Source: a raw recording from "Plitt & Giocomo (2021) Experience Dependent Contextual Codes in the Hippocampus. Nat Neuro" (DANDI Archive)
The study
Head-fixed mice ran virtual linear tracks whose appearance was blended between two extremes (morph 0 and 1), while hippocampal CA1 was imaged through an implanted cannula. Mice differed in how often they had seen intermediate morphs. The study asks how prior experience shapes how CA1 represents position and context.

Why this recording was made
It is one of many sessions, not chosen for its content. Awake female F5 (CaMKII-cre, frequent morph group) runs for rewards. Two-photon imaging of GCaMP6f in excitatory neurons of the CA1 pyramidal layer; it brightens as calcium rises. Left: fluorescence. Right: same field, rise above each pixel's clip median divided by local noise; fine speckle is noise. Clip 0-44.95 s, 140 frames, about 0.32 s apart; each averages 5 raw frames, with smoothing over neighbours, 2x2 binning and rigid alignment, so brief events are blurred. No bleaching correction; scale not recorded. Laps: 32 (morph 0.75) to 1.2 s; 33 (morph 1) 2.8-19.0 s; 34 (0.75) 20.6-36.1 s; 35 (0) from 37.6 s. Rewards 10.3 s (285 cm), 28.5 s (263 cm). Licking 9.3-14.6, 26.0-32.3, 44.2-44.8 s. Nearly still about 10-14 and 28-30 s.

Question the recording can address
Which cells become active, when, and how does this relate to position, morph, running and reward?

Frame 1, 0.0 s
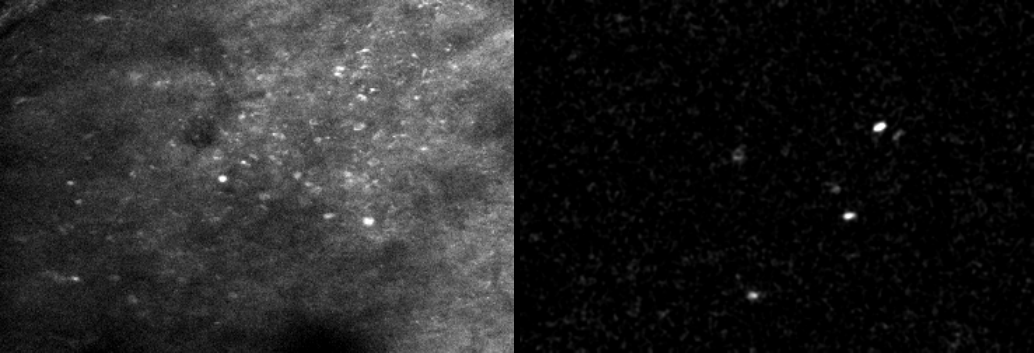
This is hippocampal CA1 in an awake mouse, where excitatory pyramidal neurons are packed in a thin layer and carry GCaMP6f. Spiking, especially in bursts, lets calcium into the soma, and the indicator brightens and then fades over roughly a second or more, so each signal trails the firing behind it. In other CA1 work, many of these cells are place cells, each firing in a limited stretch of track, and a change of context can shift, rescale or silence those fields (remapping). Blending the tracks probes whether this code changes gradually with morph or switches, and how reward and stopping alter it.

F5 is now finishing lap 32 (morph 0.75), and activity is sparse: three cells stand strongly above their own medians, while a few others are weakly raised, including one with a ring-like outline that fits indicator in cytoplasm around a dim nucleus. The two brightest somata in the raw image are not among them, so their brightness reflects a high baseline, perhaps from heavy expression or sustained calcium, not a transient now. The active cells may have fields near the track's end, but they could equally be carrying calcium from firing before the clip began; one frame cannot separate these.

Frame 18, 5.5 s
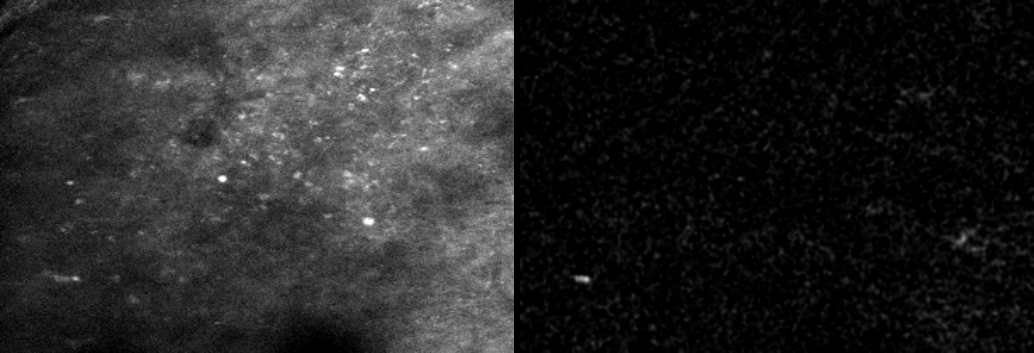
Different pyramidal cells fire in turn as F5 leaves lap 32 and starts lap 33, so activity stays sparse while its members change. Two of the three cells active at first have faded or nearly faded by 1.0 s, and the third dims by 1.9 s, as expected when firing stops and calcium is cleared.

Between laps, a cell at the left and another at the right light up by 1.9 s, joined by an upper cell at 2.6 s. Within about 0.4 s of the morph 1 lap starting, another cell flares strongly, with weaker ones near the middle of the field and at the lower-left edge; all have largely faded by 4.5 s. The strongest sits beside the brightest early cell and matches that cell's weakly raised neighbour.

This turnover resembles place fields being crossed, perhaps with cells tuned to the lap's end or start, but one pass cannot show tuning to position or morph. An elongated structure at lower left stays raised from about 1.0 to 5.5 s, suggesting repeated firing rather than one burst. From 4.9 s little else is active although F5 is running fast, so running alone does not guarantee visible firing in this field. The faint haze at right could be neuropil activity or a slight focus shift.

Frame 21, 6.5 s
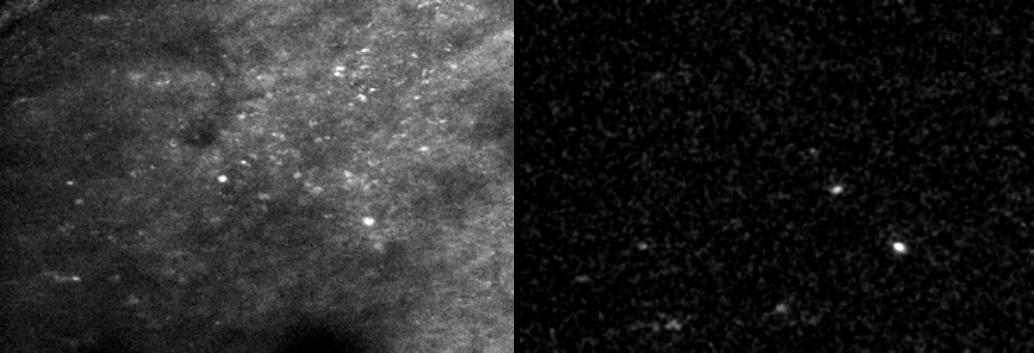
Activity passes to a new set of pyramidal cells about 3.7 s into the morph 1 lap, while F5 is still running and well before the reward. A cell just below the brighter of the two high-baseline somata begins to rise at 6.1 s and is strongly active by 6.5 s. A second, nearer the middle of the field, goes from barely detectable to bright over the same last step. Such steep, compact rises fit bursts loading the soma with calcium, though temporal smoothing blurs their true onsets and order.

The elongated structure at lower left, raised since about 1.0 s, meanwhile fades almost to baseline, so its prolonged firing has probably ended. The diffuse activity at right also subsides, and weaker patches appear near the lower edge.

This handover is what crossing successive place fields would produce, but the new cells' firing must recur at the same position on later laps to support that. Neither licking nor reward can explain it here.

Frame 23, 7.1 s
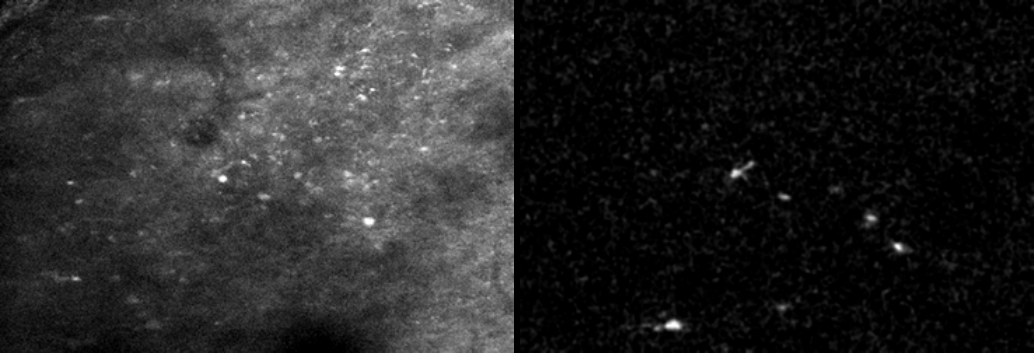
The active set turns over again about 4.3 s into the morph 1 lap, with at least four pyramidal cells rising one after another. By 6.8 s a cell at the lower edge, one of the weak patches at 6.5 s, has become strongly active, and another appears near the middle of the field; both persist. By 7.1 s two more have risen from faint traces, each beside one of the high-baseline somata. The one by the left soma includes a thin branch, probably a dendrite in the focal plane that calcium enters as spikes spread back into it, though a neighbour's process is possible. A shift of the tissue is unlikely, since the right high-baseline soma holds its place and other bright cells show no matching rise.

The middle cell active at 6.5 s is nearly gone by 7.1 s, suggesting a brief burst, while the other bright one only begins to dim. Staggered starts and stops fit overlapping place fields, still on one pass and over 2 s before licking.

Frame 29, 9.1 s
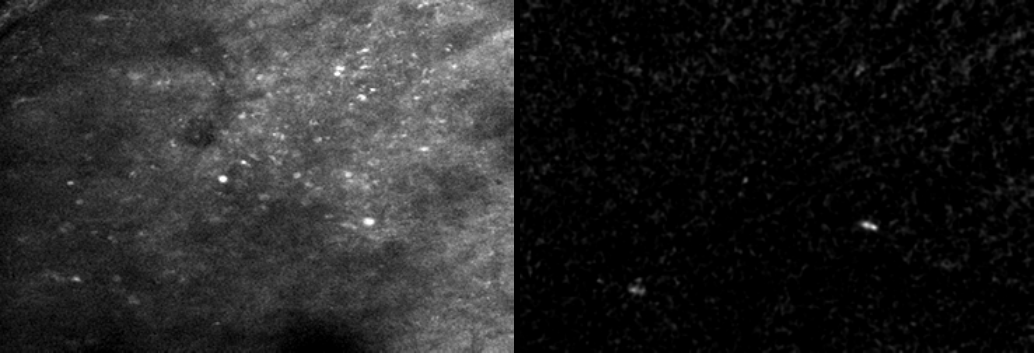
CA1 first recruits one more strongly active pyramidal cell, then falls nearly quiet as F5 nears the start of licking. Barely detectable at 7.1 s, this cell at the right rises by 7.4 s and peaks near 7.8 s, with fine branches fanning from its soma. These are probably its own dendrites, filled with calcium by back-propagating spikes or dendritic spikes during a strong burst. The branches largely vanish by 8.1 s while the soma fades over another second, consistent with faster clearance from thin processes, though their weaker signal would also sink into noise sooner.

The lower-edge cell and the branched cell by the left high-baseline soma fade by about 8 s. Beside the right one, two touching bodies brighten together, but later only the lower strengthens again, to 9.1 s, suggesting two neighbours firing separately. Another cell, at lower left, emerges by 8.7 s.

The thinning precedes both reward and recorded licking, so neither can trigger it; position or a speed change could.

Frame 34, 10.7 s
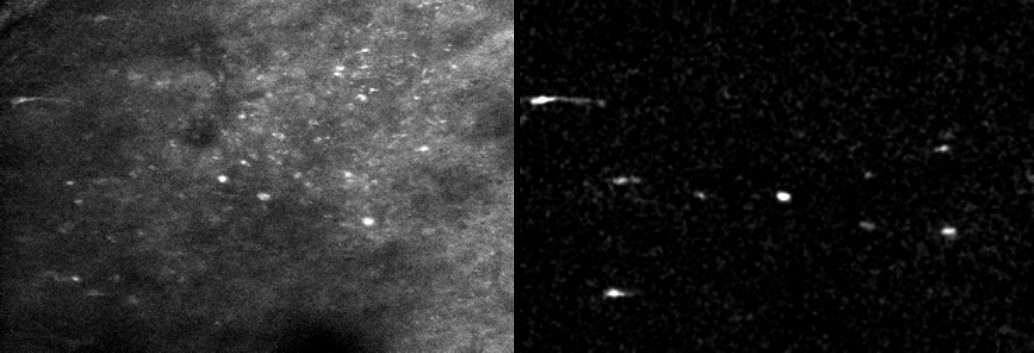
CA1 swings from near-silence to a new active set as F5 starts licking, slows almost to a stop at about 285 cm and is rewarded at 10.3 s. The cell beside the right high-baseline soma keeps strengthening until about 10.0 s, then collapses by 10.7 s. Between the two high-baseline somata, the cell that was weakly active at 6.8-7.1 s rises from a trace at 9.7 s to strong by 10.0 s and holds, while another, to the left of the left soma, peaks and fades within a second. An upper-right cell climbs slowly from about 9.7 s. All these rises start before the reward, so delivery cannot have started them; position, slowing, licking or anticipation could.

A second group, including a lower-left cell and one at the far right, strengthens at 10.3-10.7 s, too close to reward to order against it. At upper left, a cell lights up with a long thin process, probably a dendrite loaded by a strong burst.

In other studies some CA1 cells fire at positions set relative to reward while others keep to the track (PMC12229899), and immobility brings synchronous ripple-associated firing; these staggered rises do not distinguish them.

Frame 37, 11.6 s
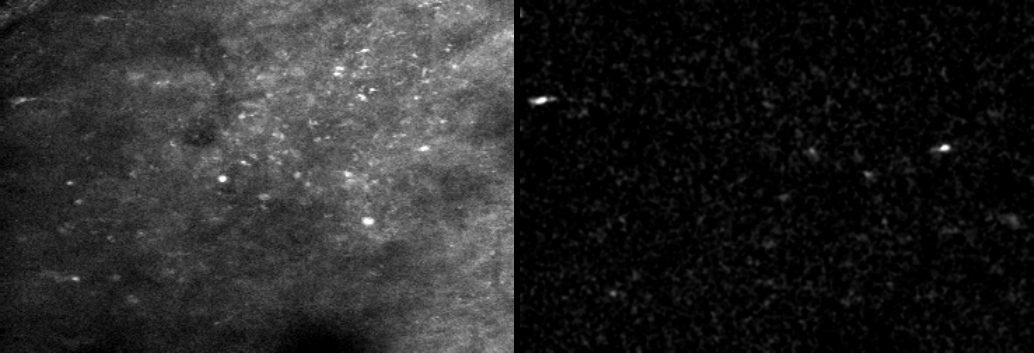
CA1 falls back toward quiet while F5 stays nearly still and keeps licking, with most of the cells recruited around reward losing their calcium together. The strong cell between the two high-baseline somata, the lower-left cell, the paired bodies at left and the lower of two cells at right all dim steadily and are at or near baseline by 11.6 s. Their firing has probably stopped or sharply dropped, leaving calcium to be cleared.

Since F5 has barely moved and licking continues, neither location nor licking alone sustains these cells. In other work, place-cell firing often drops when running and theta stop, which would fit, as would brief firing around slowing or reward.

Two cells differ. The upper-left cell loses signal in its long process while its soma stays bright, consistent with faster dendritic clearance. The upper right cell strengthens by 11.0 s and holds, suggesting continued firing after reward and during the stop. A small neighbour to its left rises only briefly.

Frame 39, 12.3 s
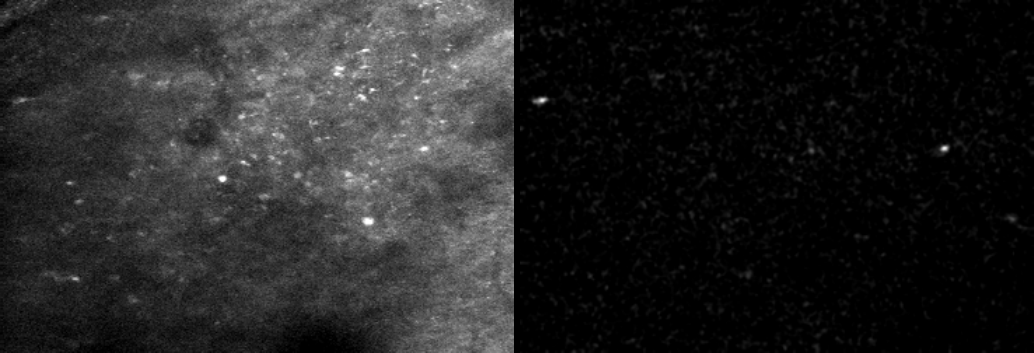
CA1 loses almost all of its remaining reward-time activity while F5 remains nearly still and licking. No new pyramidal cell becomes clearly active, and the faint remnants of the reward-time group, including the cell between the two high-baseline somata, sink to or close to noise.

Only the upper-left and upper-right cells still stand out, and both now shrink and dim slowly. The upper-right cell, which had held its signal, therefore has probably reduced or stopped firing by about 12 s. Calcium left from an earlier strong burst could account for much of what remains, so these signals need not mean ongoing firing.

Continued licking without new recruitment again argues against licking alone driving the earlier group. No synchronous burst appears, although ripple-associated firing of one or two spikes per cell could escape detection after this averaging. The quiet fits a loss of running-related drive, but the field was at least as quiet around 5 s while F5 ran, and time since reward changes too, so the cause cannot be isolated here.

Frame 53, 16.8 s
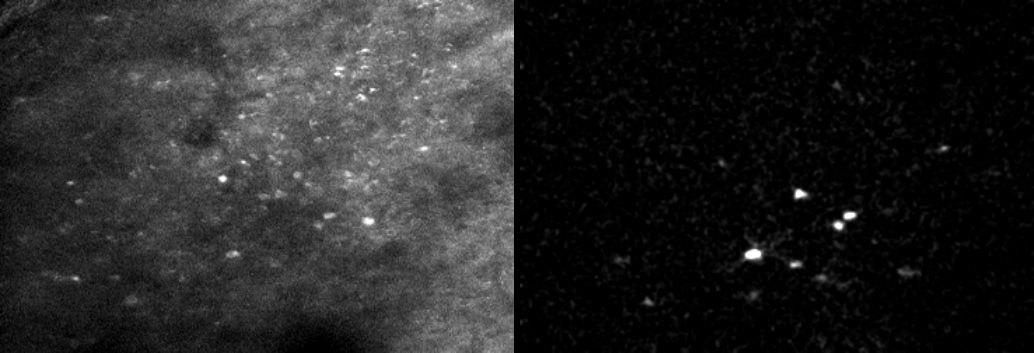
CA1 first empties of detectable activity, then recruits a new pyramidal set after F5's stop and licking have ended. The upper-left and upper-right cells sink almost to noise by 12.9 s, supporting leftover calcium over sustained firing. The near-silence lasts to about 15.2 s, through the end of the stop near 14 s and of licking at 14.6 s.

A cell between the two high-baseline somata appears at 15.5 s and is strongly active by 15.8 s, with a few weaker ones. It is not the reward-time cell, which lies beside it and stays silent as F5 leaves 285 cm. It weakens by 16.8 s as a close pair left of the right high-baseline soma and two cells lower in the field rise. The brighter lower cell shows fine radiating processes, probably its own dendrites loaded by a strong burst. The upper-right member of the pair sits at the site of a cell active at the end of lap 32, the first sign of late-lap firing that recurs.

This staggered onset fits the return of running-related drive and place fields beyond the reward. The lag behind movement is at most about 1.5 s, so slow resumption and calcium build-up could explain it.

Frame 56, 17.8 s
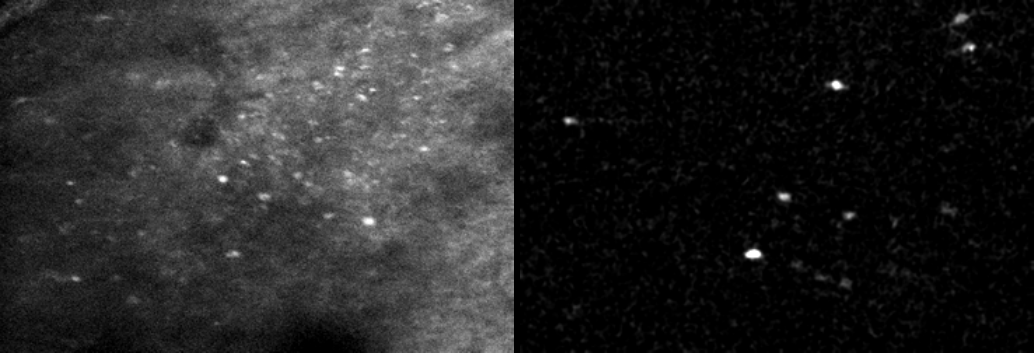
CA1 hands activity to another pyramidal set as F5 nears the end of the morph 1 lap, about 1.2 s before it finishes. The cell between the two high-baseline somata drops sharply by 17.1 s and is nearly gone by 17.5 s. The close pair does not fade together: the lower-left member leads, while its partner stays strong until 17.5 s, so the two probably stopped firing at different times.

The bright lower cell loses its fine processes by 17.5 s while its soma remains intense, consistent with faster dendritic clearance; continued weaker firing or leftover calcium could both hold the soma up.

Meanwhile an upper cell climbs from a trace to strong by 17.5 s. At the left, the cell that lit up between laps 32 and 33 flares again with a thin process; it is not the upper-left cell active around reward, which stays dark. By 17.8 s two cells at far upper right have joined, and the cell between the somata that fired around reward is active again, although F5 is now running near 400 cm without licking or reward. That cell therefore fires in more than one part of the lap. Successive fields near the track's end remain plausible, but lap 34 must repeat them.

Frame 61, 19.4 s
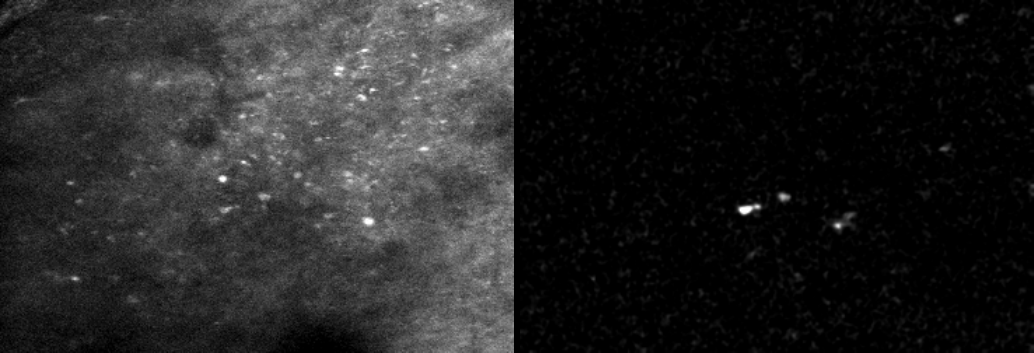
CA1 completes the morph 1 lap by letting one active set fade and recruiting a smaller one across the lap boundary at 19.0 s. One far upper-right cell peaks at 18.1-18.4 s with a long thin process, probably its dendrite loaded by a strong burst. The process disappears by 19.1 s while its soma is still fading. Its neighbour and the upper cell lose their signals within about the same second.

The strong lower cell stays intense to 18.4 s, then is nearly gone by 19.4 s. A fall that fast suggests continued firing kept it bright earlier, rather than leftover calcium alone. The cell near the left high-baseline soma peaks with the upper-right pair but fades more slowly.

As they decline, a cell just below that soma appears at 19.1 s and is strong by 19.4 s, with a weaker one rising left of the right high-baseline soma. Firing could have begun just before the lap ended, so these may reflect the track's end or the change of context; the next lap boundary can test this.

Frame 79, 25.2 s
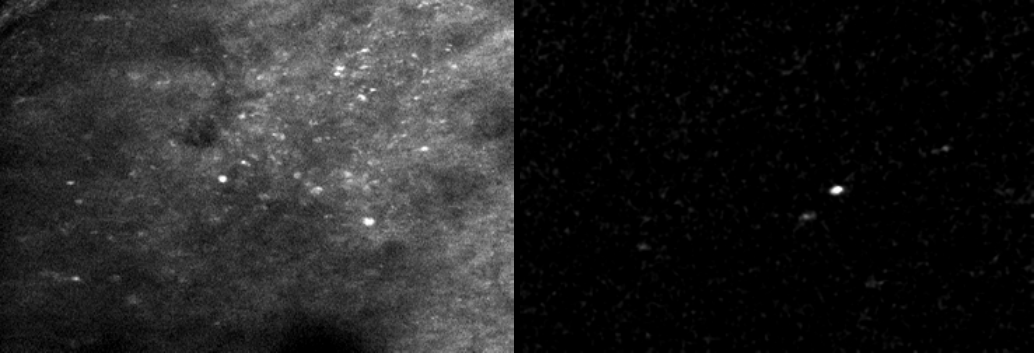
CA1 carries only a small, changing active set from the gap between laps into the first 4.6 s of lap 34 (morph 0.75). The cell just below the left high-baseline soma outlasts the lap 33 boundary, weakening by 20.4 s as a cell above it becomes strong. An upper cell also lit up in the previous gap, but at a different site, so that one did not repeat.

As lap 34 begins both lose their calcium, and a cell at the far right edge is active from about 20.7 to 21.7 s, followed by one low in the field. A cell beside the right high-baseline soma, its weaker left neighbour and a lower-edge pair are active at 22.3 s. The first also fired at about 7-8 s in lap 33, but there F5 was past 220 cm and here it is near 100 cm, so position alone does not explain it.

After a near-silence, one cell between the high-baseline somata is strong from 23.6 to 25.2 s, with a faint neighbour. It is the middle cell that fired at 6.5 s, and F5 was then at about 200-215 cm against roughly 180-215 cm now. Recurrence at nearly the same place, at different times into the lap, makes it the first good candidate for a place field shared by morphs 1 and 0.75.

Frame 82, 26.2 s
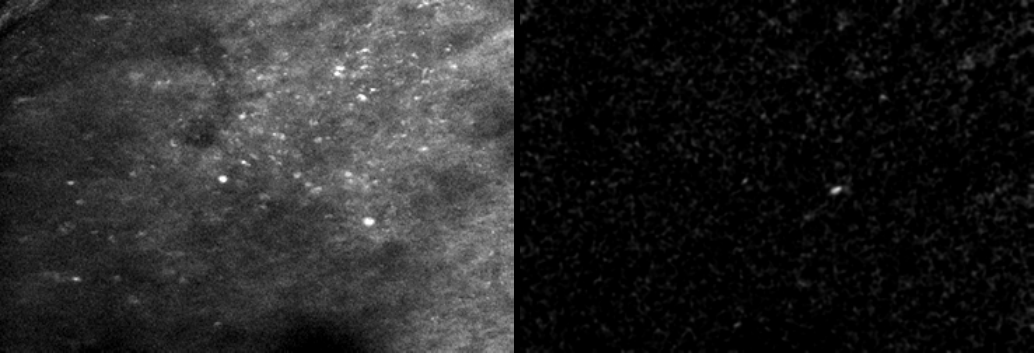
CA1 recruits no new strongly active pyramidal cell as F5 starts licking about 2.5 s before the reward, and the small set already active loses its calcium. The cell between the high-baseline somata stays bright to 25.9 s, then dims by 26.2 s. It has held its signal for over 2 s, against well under a second in lap 33. F5 now moves at only about 12 cm/s and gains under 30 cm from 24 to 26 s, whereas in lap 33 it ran through the same stretch at about 30 cm/s, so a place cell would simply have stayed inside its field for longer. Its fainter lower-left neighbour persists nearly as long and is almost gone at 26.2 s, so the two may have stopped firing at about the same time.

Slowing can also explain why few new cells appear, since little new track is being crossed. Activity thinned just before licking in lap 33 too, when F5 had likewise slowed, but two approaches cannot separate position and speed from reward anticipation.

A weak haze grows at upper right as speckle rises across the field. It could be neuropil activity, but a slight focus shift is equally possible.

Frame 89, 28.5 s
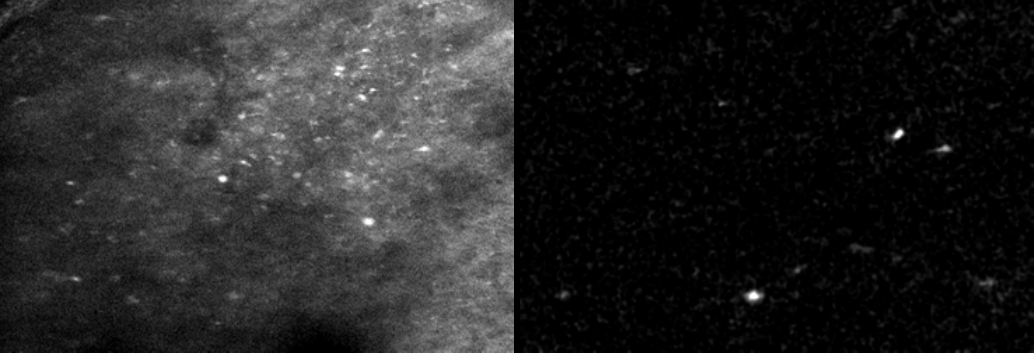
CA1 again goes from near-silence to a new pyramidal set as F5 licks, slows and reaches reward at 28.5 s. The cell between the high-baseline somata loses its remaining calcium by about 27.2 s. As it fades, a far upper-right cell with a short process, probably its dendrite, peaks near 27.2 s and is gone by 28.5 s, so its firing was brief.

By 27.8 s an upper-right cell and one near the lower edge have risen. The first is strong by 28.1 s; it is the cell that flared at the start of lap 33 and it was silent around that lap's reward. The second climbs to 28.5 s.

A third, right of the first, begins to rise at about 28.1 s and is clear by 28.5 s. It is the upper-right cell of the lap 33 reward. On both laps it starts roughly half a second before reward, although reward came at 285 cm then and 263 cm now, so it is the best candidate for activity tied to the reward approach. Delivery cannot have started it, but slowing, licking and anticipation still coincide, and two rewards are few. The other lap 33 reward-time cells do not return here, so most of that set is not shared.

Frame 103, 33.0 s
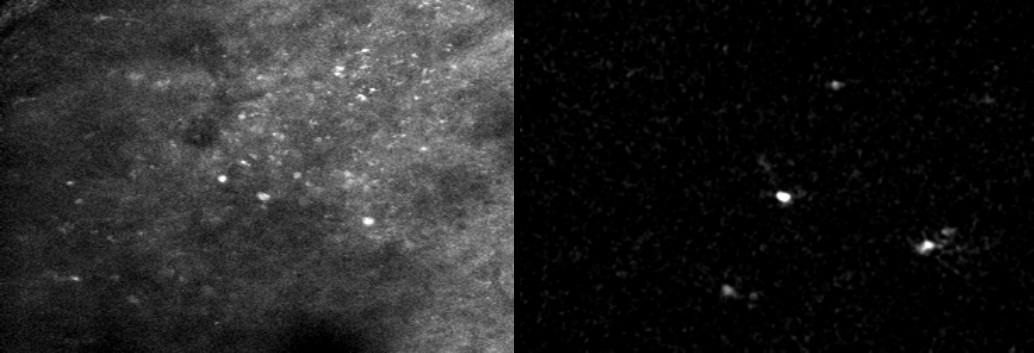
CA1 falls quiet through F5's second stop, then recruits a new pyramidal set within about a second of F5 moving off. The first upper-right cell loses most of its calcium by 29.1 s, and the lower-edge cell by 30.1 s. The reward-approach cell beside the first strengthens after reward and fades slowly to about 31.4 s, as it did in lap 33. A cell beside the right high-baseline soma flares at 30.1 s and almost vanishes by 30.7 s, so immobility does not silence every cell.

F5 stays at about 264 cm until 32 s, and the new set appears at 32.7 s, so recovery follows movement closely; licking continues to 32.3 s and neither sustains nor prevents firing. By 33.0 s a cell between the high-baseline somata is strong, and another at right shows fine branches, probably dendrites.

The first of these is the lap 33 reward-time cell. There it rose at about 275-285 cm, together with the reward-approach cell; here it stays silent through licking and reward at 263 cm and fires only as F5 moves on, at very roughly 280-310 cm. That dissociation favours position over reward for this cell. It did not fire when F5 left 285 cm in lap 33, however, so the match is incomplete, and the first cell to fire after that stop is silent here.

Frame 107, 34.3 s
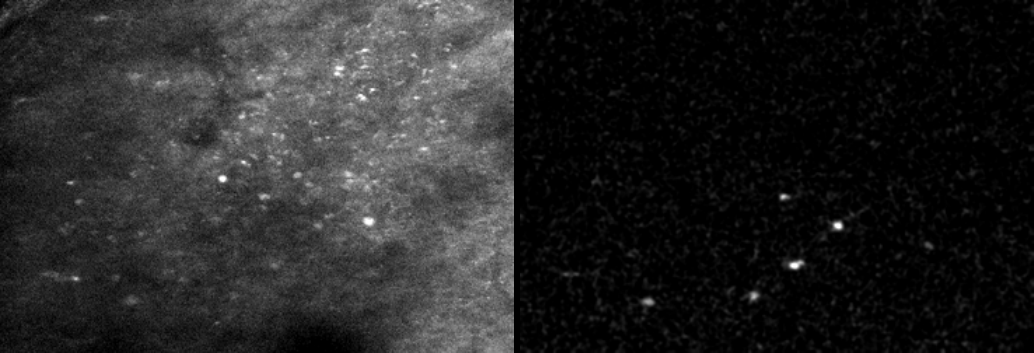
CA1 passes activity from the first post-reward set to a second about 2 s before lap 34 ends, with F5 no longer licking. The right-hand cell loses its fine branches by 33.6 s and most of its somatic calcium by 34.3 s, while the cell between the high-baseline somata stays strong to 33.6 s, then falls quickly, so its firing probably outlasted the other's.

In a lower pair, the left cell fades as the right strengthens, suggesting separate firing. A cell below the fading middle one builds from 33.6 s, and another, left of the right high-baseline soma, jumps from a trace at 34.0 s to strong with a thin process at 34.3 s, probably its dendrite loaded by a burst. A lower-left cell also rises.

These last three are cells that fired in lap 33 at about 16.5-17.5 s. F5 was then at roughly 350-400 cm, against about 335-365 cm as they rise now, and licking had ended at different delays. Their joint return favours a late-track position code shared by morphs 1 and 0.75. It is not complete, since the brightest lower cell of lap 33 is silent now, and distance or time since the stop is similar on both laps.

